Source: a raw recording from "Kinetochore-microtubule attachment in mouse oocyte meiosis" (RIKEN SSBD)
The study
The authors ask how the stability of attachments between kinetochores and spindle microtubules is regulated in space and time during meiosis I in mouse oocytes, looking at kinases, phosphatases and the kinetochore protein BubR1.

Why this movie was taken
It is one of a set of recordings of oocytes expressing mEGFP-BubR1, either wild type or a mutant the archive names 3A. Which one this oocyte had is not recorded; the file name says "BubR1-CAD", which the record does not explain. Left panel: confocal fluorescence, maximum projection of 17 planes 1.5 µm apart; green is mEGFP-BubR1, magenta is H2B-mCherry (chromosomes). Right panel: transmitted light, middle plane only. 0.068 µm per pixel, field about 30 µm. 64 frames, about 15 min apart, 0 to 943.6 min; the stage at the first frame is not recorded. 14 frames are missing and black. Jumps of the whole field are probably re-centring. Images are smoothed, gamma 0.8, with one fixed contrast per channel, so a weak channel may show mostly background; bleaching is uncorrected. The projection hides depth. Nobody chose this recording for what it shows.

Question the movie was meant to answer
Where is BubR1 seen over time, and how do the chromosomes behave in an oocyte expressing this form of it?

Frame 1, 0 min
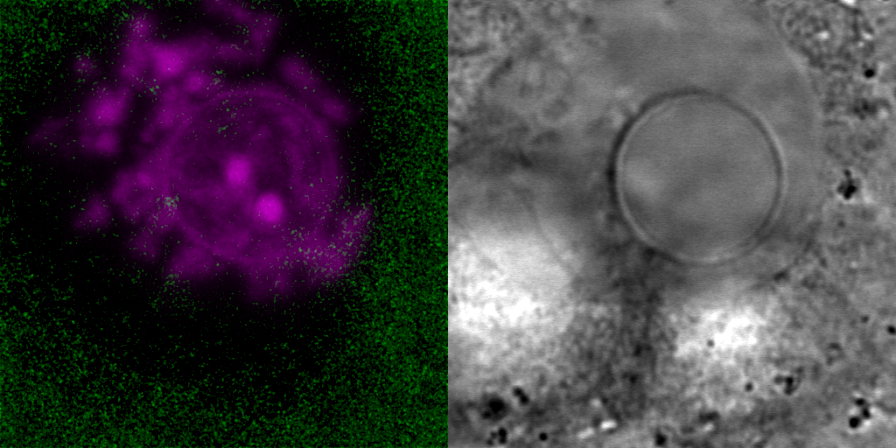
This is a fully grown or nearly grown mouse oocyte still arrested in prophase I, with its nucleus, the germinal vesicle, intact. Transmitted light shows the smooth nucleoplasm bounded by a faint curved envelope against granular cytoplasm, and inside it a nucleolus about 11 µm across. H2B-mCherry marks chromatin that rims this nucleolus and extends around it in uneven clumps, so the bivalents are not yet individualized; the two brightest spots are probably compact heterochromatin (chromocentres).

From other work, a rise in Cdk1 activity breaks down the envelope, the chromosomes condense, and a spindle assembles without centrosomes. Kinetochores then attach to microtubules over several hours before homologues separate and a polar body is extruded. BubR1 serves the spindle checkpoint and, at mitotic kinetochores, recruits PP2A-B56, which opposes the kinases that destabilize attachments. In mouse oocytes, though, a BubR1 that cannot reach kinetochores still supported both the checkpoint and stable attachments [PMC7072534], so the role of the kinetochore pool is open. The recording tests where this BubR1 form goes and whether chromosomes align and segregate with it; wild type or 3A is unknown.

For now, mEGFP-BubR1 forms no kinetochore foci. Its weak, grainy signal is lowest over the nucleus and higher around it, consistent with a cytoplasmic pool kept out by the envelope, though autofluorescence could contribute at this level.

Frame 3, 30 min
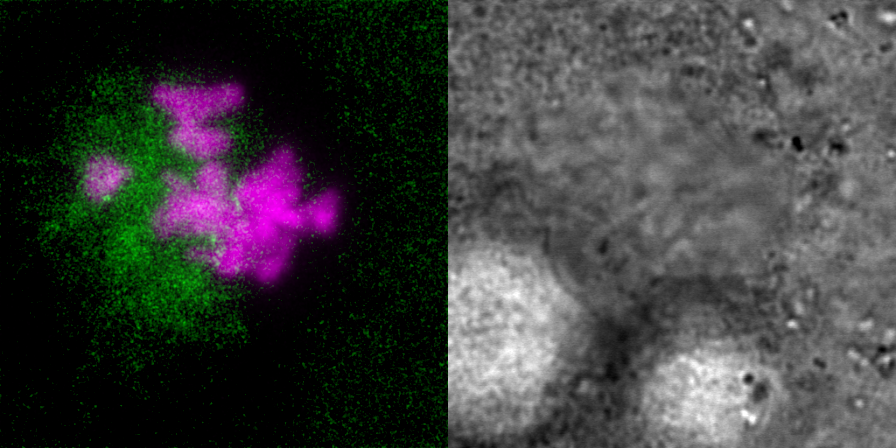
The oocyte has left prophase arrest and resumed meiosis: germinal vesicle breakdown occurred within these 30 min. Envelope outline and nucleolus are both gone, leaving a smoother, faintly streaked zone in the granular cytoplasm. Rising Cdk1 activity probably drove this, dissolving lamina and nucleolus together while condensin compacted the chromatin. H2B-mCherry fits: the diffuse chromatin has become bright, sharply edged, stubby masses, mostly clustered with one apart. They form no plate, and individual bivalents cannot be counted.

With the envelope barrier lost, mEGFP-BubR1 now forms a diffuse cloud, about 16 by 13 µm, beside and among the chromosomes and weighted to one side, while the outlying cytoplasm looks dimmer. This suggests redistribution into the former nuclear area, perhaps by association with early microtubules or nuclear remnants; neither is labelled. A few small foci at chromosome edges already stand out above the grain of the cloud, so BubR1 has probably begun loading onto kinetochores, as expected before stable attachment.

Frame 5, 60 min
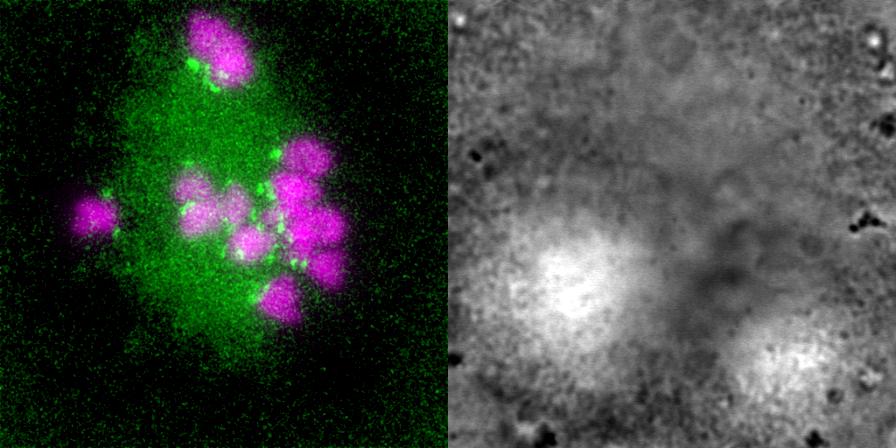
The condensed chromosomes have resolved into separate compact, rounded bodies, and mEGFP-BubR1 has loaded strongly onto their kinetochores: this is early prometaphase I. About a dozen bodies can be distinguished of the 20 bivalents expected, with the rest probably overlapping in projection. Bright BubR1 foci now sit at many chromosome edges, a strong increase on the few at 30 min. The isolated chromosome carries two foci, as expected for the two homologous kinetochores of one bivalent.

The diffuse BubR1 cloud has become brighter and larger, an oval about 20 by 12 µm with most chromosomes at its margin and several overlying it. Foci on the outlying chromosomes face the cloud, suggesting that it marks a forming microtubule mass toward which kinetochores are drawn, though tubulin is unlabelled. In other mouse oocytes, chromosomes similarly gather on the surface of the early spindle. Strong BubR1 foci are expected while attachments are immature. No metaphase plate has formed.

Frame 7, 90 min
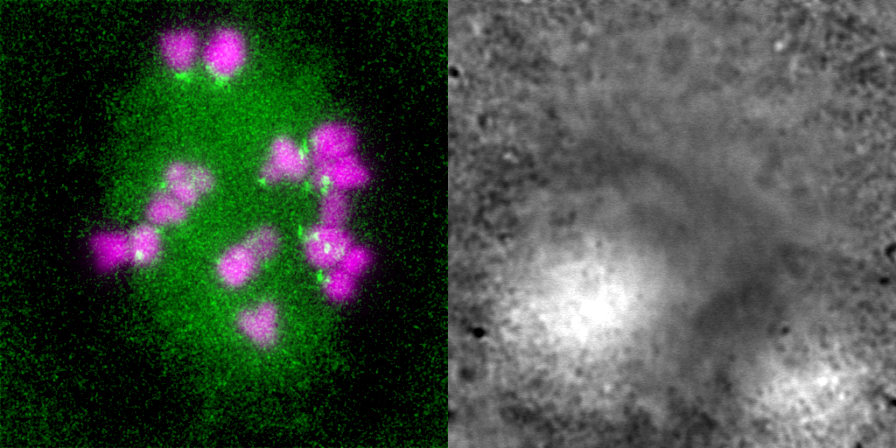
The bivalents are spreading over the surface of the BubR1-rich mass, a move from a clump toward an early prometaphase arrangement. The crowded group on one flank has loosened into smaller clusters, and most chromosomes now lie around the margin, with a few projected over the middle. About 15 bodies can be distinguished, more than at 60 min. The outlying mass at one end has resolved into two, probably neighbouring bivalents rather than separated homologues, since this is very early and each is about the size of the other bodies.

The cloud has become broader and rounder, as an expanding microtubule ball would, although tubulin is unlabelled. BubR1 foci on many marginal chromosomes still face inward, supporting kinetochore contact with that mass. In other mouse oocytes, chromosomes are carried outward along the early spindle and later form a belt. Persistent foci suggest immature attachments; those over the centre are harder to see, but the bright cloud may hide them. Neither a bipolar axis nor a plate is evident.

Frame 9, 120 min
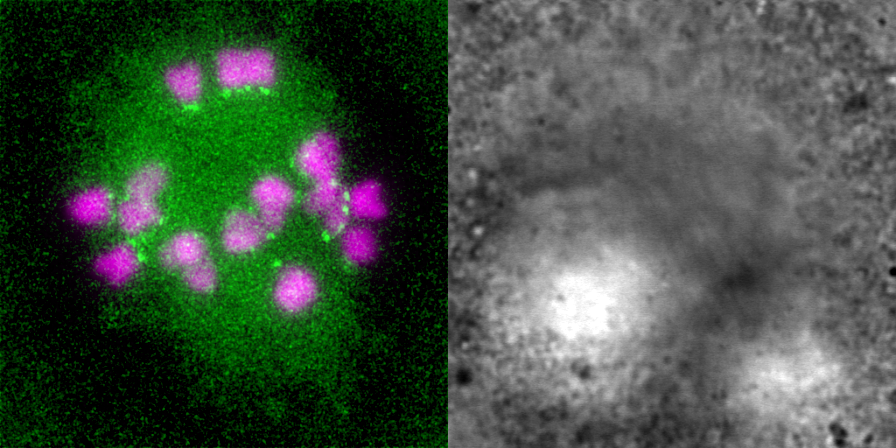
The bivalents are still rearranging on the surface of the spindle mass, and the oocyte remains in prometaphase I with no metaphase plate. The crowded flank has broken up further, leaving two bodies just outside it. Most chromosomes now lie in a loose, scattered band across one half of the mass, with a small group at the opposite margin. This may be an early prometaphase belt seen obliquely, but the projection cannot separate that from chromosomes spread over a ball.

mEGFP-BubR1 foci persist and, at the margin, still face inward. The two-lobed body in the isolated group carries several along its inner edge, either one bivalent seen side-on or two neighbours. If it is one bivalent, both homologous kinetochores face the same side, so it is not yet bioriented. The inward orientation suggests contact with microtubules, while retained BubR1 is consistent with immature, perhaps lateral, attachments. The diffuse BubR1 pool still fills the mass without evident poles.

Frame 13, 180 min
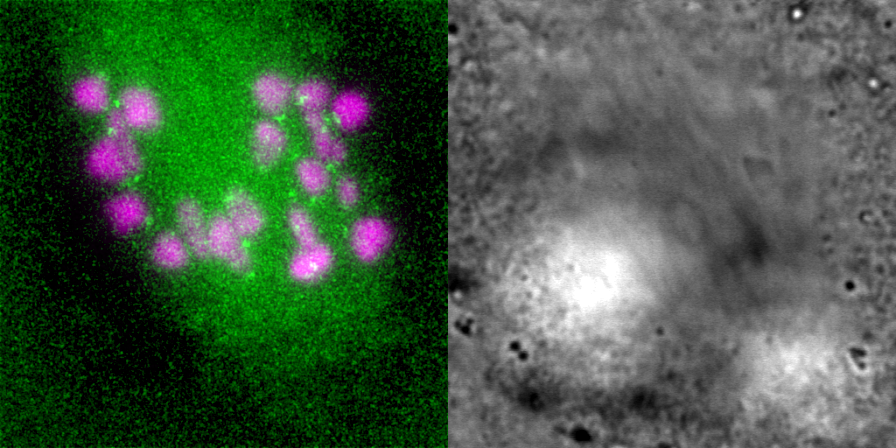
The bivalents are being gathered into a prometaphase belt around the spindle mass. The group at one end left that margin after 135 min and moved inward along the surface within about 30 min, while the others shifted more gradually. By 180 min the chromosomes form an open arc around a chromosome-poor centre, probably a ring seen obliquely. This strengthens the belt reading at 120 min. Microtubule motors, including chromokinesins pushing on chromosome arms, probably drive the movement.

The BubR1 cloud now extends well beyond the arc on both sides, and faint oblique striations have appeared in transmitted light. Both fit microtubules organizing along an axis, though poles are not evident.

BubR1 foci persist but are smaller and less conspicuous than at 120 min. The diffuse BubR1 pool brightened over the same hour, so bleaching alone does not explain this; BubR1 is probably leaving maturing kinetochores, and the brighter cloud also hides them. Some chromosomes appear elongated, and one rod had a focus just off its tip at 165 min. This could be early pulling on a kinetochore, but stable biorientation is not shown, and there is still no compact plate.

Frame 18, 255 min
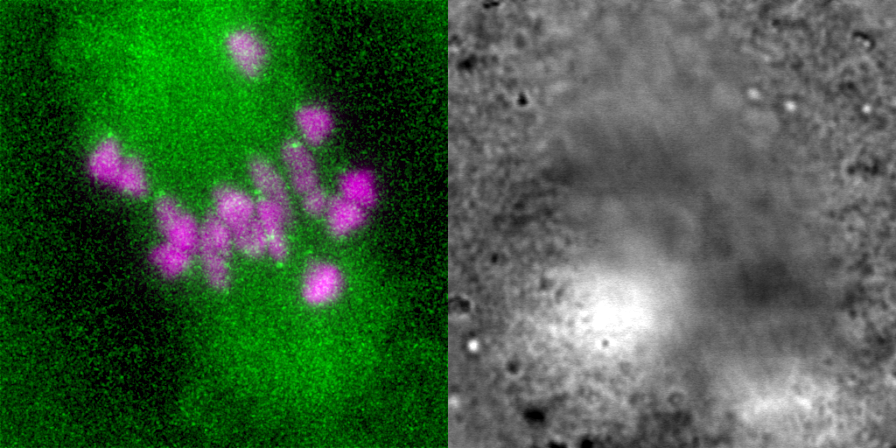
The bivalents are congressing toward the equator of a spindle that now appears bipolar: this is late prometaphase I. The open arc has closed gradually into an uneven band, and the diffuse BubR1 pool has resolved into two lobes, one on each side of it, probably the half-spindles. Rotation of an oblique ring toward edge-on could account for part of this flattening.

Several bivalents have become rods roughly parallel to the inferred axis, clearest from 210 min onward. At 240 min, small BubR1 foci lay on both pole-facing sides of the central group. Together these suggest that homologous kinetochores are being pulled toward opposite poles, although individual pairs cannot be assigned securely. The foci have weakened further while the diffuse pool has held its brightness, which fits loss of BubR1 from maturing attachments better than bleaching.

Alignment is incomplete. One bivalent failed to join the band and by 255 min lies well inside the larger lobe, perhaps because its attachment to one pole dominates. Another remains just off the opposite face.

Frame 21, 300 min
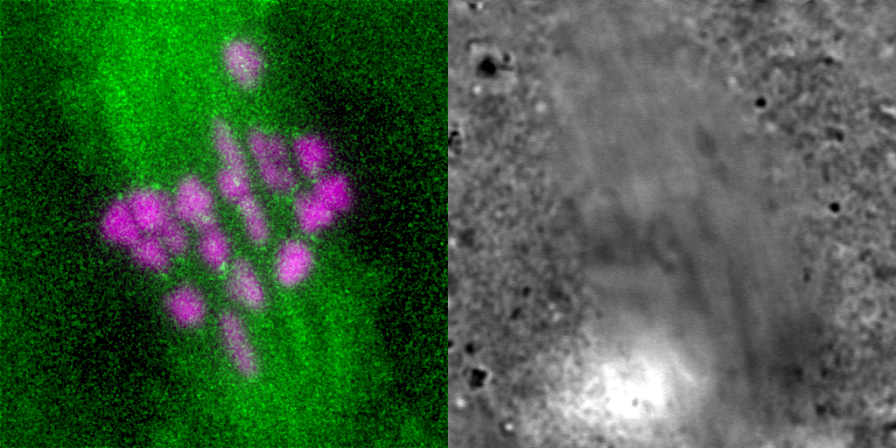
The spindle's bipolar architecture has become clearer, but congression has not tightened into a plate, so this is still late prometaphase I. Fine striations now run through both diffuse BubR1 lobes, and matching lines in transmitted light extend past the chromosomes. These strengthen the half-spindle reading and suggest that BubR1 decorates or fills spaces among microtubule bundles, although tubulin is unlabelled.

More bivalents are rods parallel to this axis, consistent with their kinetochores being pulled in opposite directions. They are staggered along it, however: by 270 min a rod and a rounded body projected toward the smaller lobe, and the rod lay nearer the band at 285 min, then farther out at 300 min. On the other side, a marginal bivalent drew back toward the band after 285 min, while the outlier deep in the larger lobe stayed put. Pulling forces are probably still unbalanced.

Small BubR1 foci, seen at some rod ends at 270 min, are now sparse and faint, although the diffuse pool is as bright as before. Maturing attachments therefore explain this better than bleaching, with the bright pool hiding what remains; poor alignment still cautions against assuming correct attachment.

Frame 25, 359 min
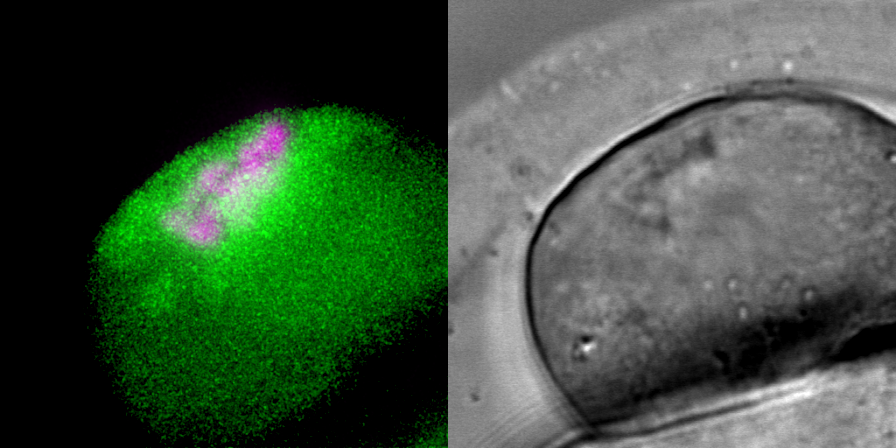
The oocyte has passed through anaphase I and extruded what is most likely its first polar body. By 330 min the bivalents had been replaced by more numerous, smaller bodies strung over about 24 µm of the spindle axis, as expected if separase had cleaved arm cohesin and released the homologues. No tight plate was seen beforehand, and the two sets were loose, with bodies still between them; these could be laggards or unseparated bivalents. No cell edge lay in the field then, so anaphase probably began before the spindle had reached the cortex. BubR1 foci had all but gone while the diffuse pool was at its brightest so far, consistent with checkpoint silencing and not with bleaching alone.

By 359 min tracking had followed one set to the cell edge. A membrane-bounded lobe, more than 20 µm across, lies beneath the zona pellucida and is separated from the neighbouring cytoplasm by a boundary, so cytokinesis is advanced or complete. Its chromosomes have clumped into an uneven bar near the outer cortex, beside a bright BubR1 haze that is probably spindle remnant. The oocyte's own set is out of view, so equal segregation cannot be judged.

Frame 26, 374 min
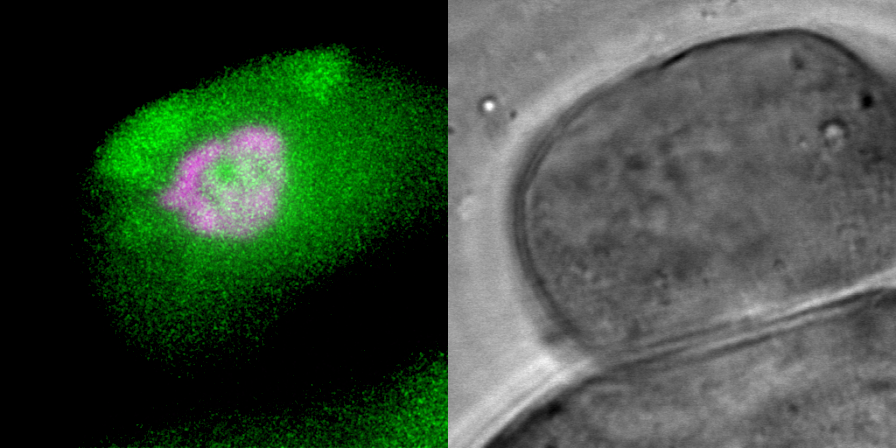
The chromosome set in the presumed polar body has reorganized from an uneven bar into an open ring about 8 µm across. The rim is broad, smooth and lobed, with weaker H2B-mCherry over part of the interior, so individual chromosomes can no longer be followed. The set may have fused into a telophase-like cup or rosette, but a bar seen edge-on would also look like this if the polar body or spindle remnant had turned. Edges are softer, yet no nuclear envelope is evident in transmitted light, so nuclear reformation is not established.

Diffuse mEGFP-BubR1 now lies inside the ring, perhaps in spindle remnant enclosed by the chromosomes, and distinct kinetochore foci are not evident. Two brighter BubR1 patches near the outer cortex are unexplained; microtubule-rich or locally thicker cytoplasm are possible.

A continuous double boundary now separates this cell from its neighbour, strengthening the case for completed cytokinesis. The lobe spans at least 26 µm, which is large for a mouse polar body, so division may have been less asymmetric than usual.

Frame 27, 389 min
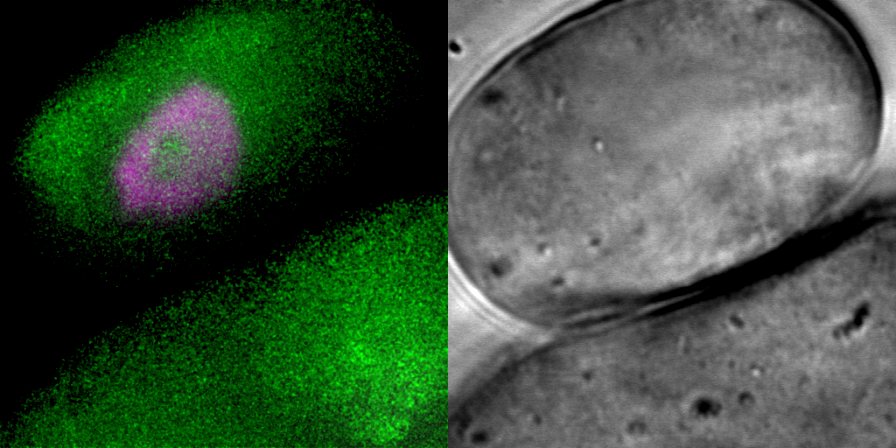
The chromosome set in the presumed polar body has fused into a more continuous, smoother mass. The lobed ring has filled in to a broad, soft-edged disc about 9 µm across with a central gap of about 3 µm, and H2B-mCherry is more even and dimmer. In other mouse oocytes, chromosomes partly decondense in a brief interkinesis about 40 to 80 min after anaphase begins [PMC6680117], so the timing allows some loosening here. However, the chromatin covers little more area than at 374 min, and BubR1 across the cell faded by a similar fraction, about a quarter, so tilt or depth could produce the softness. Transmitted light still shows no clear nuclear envelope.

The mEGFP-BubR1 inside the gap has weakened, and the two cortical patches have become less distinct, with one broad haze left at one end. Disassembly of spindle remnant could release this pool, but the overall fading and the lack of a tubulin label leave that open. No kinetochore foci are evident.

Nearly the whole small cell is now in view, about 30 by 20 µm, supporting unusually large polar-body extrusion. Its neighbour, presumably the oocyte, holds a diffuse BubR1 concentration that could lie near its spindle; its chromosomes remain out of view.

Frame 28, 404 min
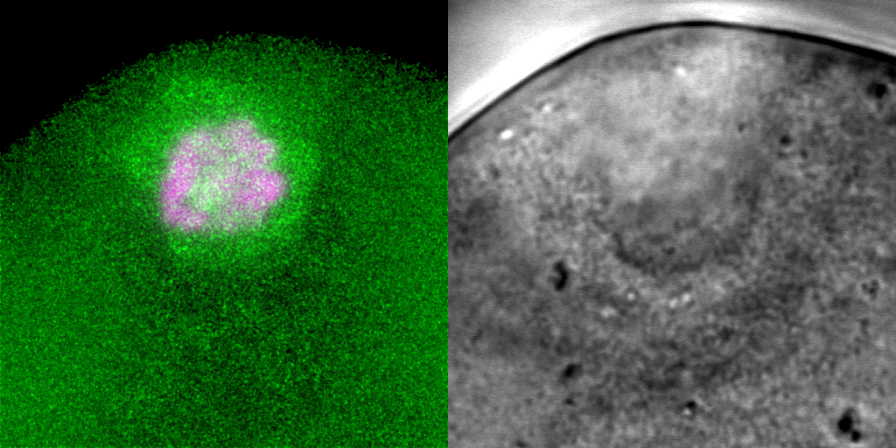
The tracking has most likely moved to the set kept by the oocyte, so the difference from 389 min compares two sister sets and is not a 15-min transformation. The granule-rich cytoplasm resembles the larger neighbour seen before, though the missing polar body leaves its identity inferred. Its chromosomes lie about 5 µm beneath the cortex in a lobed cluster about 8 µm across, brighter at the rim, probably a ring seen near end-on.

The lobes look sharper and brighter than the polar body's smooth chromatin, suggesting that the oocyte's chromosomes are still largely condensed. In other mouse oocytes, a brief interkinesis with only partial decondensation follows anaphase I [PMC6680117]; Cdk1 activity then rises again without DNA replication and a meiosis II spindle forms. A diffuse mEGFP-BubR1 halo surrounds and overlies the cluster, within a granule-poor zone about 15 µm wide; both fit spindle remnant or early meiosis II spindle. Kinetochore foci cannot be separated from the grain, and the chromosomes cannot be counted, so equal segregation remains untested.

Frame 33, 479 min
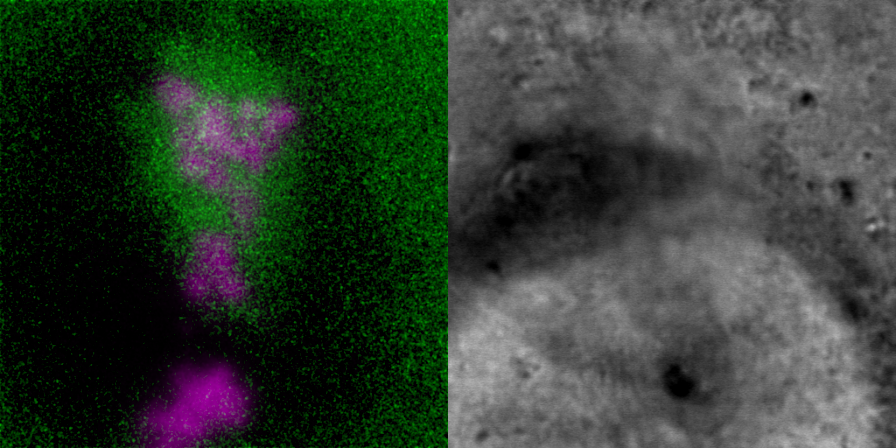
The oocyte's chromosomes are individualizing and spreading along what is probably a forming meiosis II spindle, without making a plate. From 419 to 449 min the lobed cluster loosened gradually to about 10 µm across, while the diffuse mEGFP-BubR1 halo grew a tapered end, as a focusing spindle pole would look. By 479 min the halo is elongated to nearly 20 µm, and the chromosomes are strung over about 15 µm of it, with a separate clump near the end facing the other cell. In other mouse oocytes, prometaphase II likewise begins with individualization, and most chromosomes move 6 to 7 µm from the centre, a few up to 15 µm, before congressing [PMC6680117]. A turned spindle would also reveal spread hidden in depth. Distinct kinetochore foci are not seen, but both markers have dimmed, which limits that reading.

A second, smooth H2B mass beyond this spindle, over a pale rounded cell in transmitted light, is probably the polar body's set, supporting the identity inferred at 404 min. It is compact and bright, with little BubR1 around it, so its chromosomes appear fused and not organized on a spindle of their own.

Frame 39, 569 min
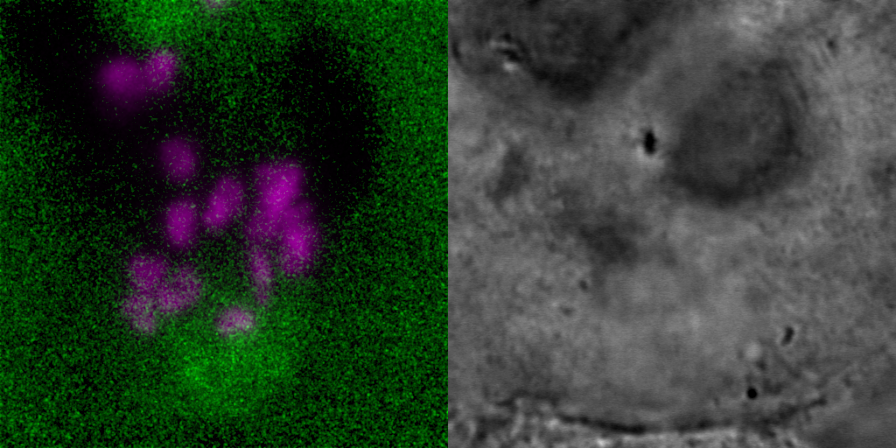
The oocyte's meiosis II chromosomes have scattered along an axis between two diffuse mEGFP-BubR1 regions, still in prometaphase and without a plate. By 494 min the loose string had dispersed into separate bodies, a few close to the polar body's set. A second BubR1 cloud is clear at the polar-body end by 524 min, and by 569 min it lies more than 20 µm from the first, with most chromosomes between them.

The two clouds could be the half-spindles of one long, poorly congressed bipolar spindle; several chromosomes at 539 and 554 min are drawn out along that axis, as pulling would do. A splitting spindle or two separate microtubule masses are also possible, since tubulin is unlabelled. Two smooth, rounded bodies, about 10 µm across and probably vacuoles or inclusions, flank the chromosomes. H2B is dim there too, so these bodies may be shading or displacing cytoplasm, and the BubR1-poor gap need not mean that the pool itself has split.

Excursions toward the poles are normal in prometaphase II, but other mouse oocytes finish congression in about 70 min [PMC6680117]; here dispersal has lasted at least 75 min and is wide. It does not resemble orderly anaphase II, because no two sets move apart toward the clouds. Some bodies gather near the cloud on the polar-body side by 569 min, without distinct kinetochore foci.

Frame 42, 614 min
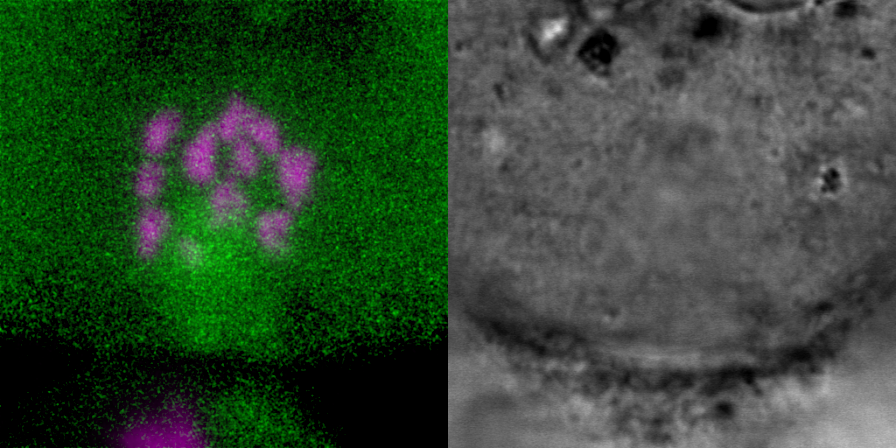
The oocyte is regathering its scattered chromosomes around one BubR1-rich mass near the cortex, so the dispersal I described at 569 min was at least partly reversible. By 584 min most chromosomes had drawn into an arc over the inner face of the cloud, with two outliers deeper in the cell. By 614 min about a dozen bodies or fewer form a cluster roughly 12 µm across, and no outlier is in view, having joined or left the field.

The diffuse mEGFP-BubR1 now forms a column about 8 µm wide, running from within the cluster to the cortex. This could be a half-spindle with its pole toward the cortex, chromosomes being pulled in by microtubules, though tubulin is unlabelled. No matching lobe lies on the other side, so it looks more one-sided than bipolar, and there is no plate. Kinetochore foci remain indistinct.

Beyond the membrane, a smooth H2B mass with faint BubR1 nearby is probably the polar body's set.

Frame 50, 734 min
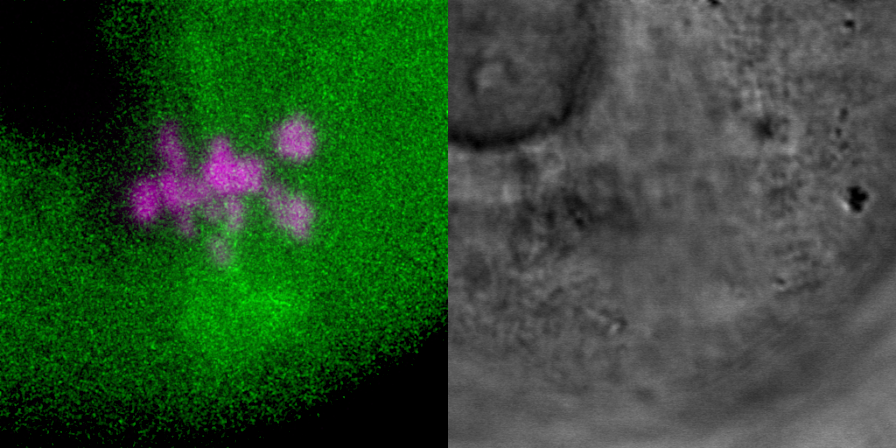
The oocyte is keeping its condensed chromosomes on the inner side of one dominant BubR1-rich mass, still without a plate or anaphase II. At 629 min about 15 bodies, more than I could resolve at 614, arched over the column, several faint ones lying within it; at 659 min they still capped and flanked it. By 719 min they form a ragged band about 13 µm long, mostly in unresolved clumps, with a few trailing toward the cloud. Clumping or a turned spindle could explain this. Two missing frames hide part of the change, but most of it had happened by 704 min.

Beyond the chromosomes there is no matching lobe, only a faint, narrow BubR1 streak on the same axis at 644 min and again from 704 to 734 min, barely above the cytoplasm. A strongly lopsided spindle is therefore likely, and a monopolar one remains possible. Microtubules may be pushing chromosome arms away from the cortical pole; a faint strand in the cloud at 734 min could be a bundle, but tubulin is unlabelled. Persisting condensation is expected of an unfertilized oocyte in meiosis II. Kinetochore foci remain indistinct.

The large round body nearby lacks both H2B and BubR1, favouring a vacuole over a nucleus.

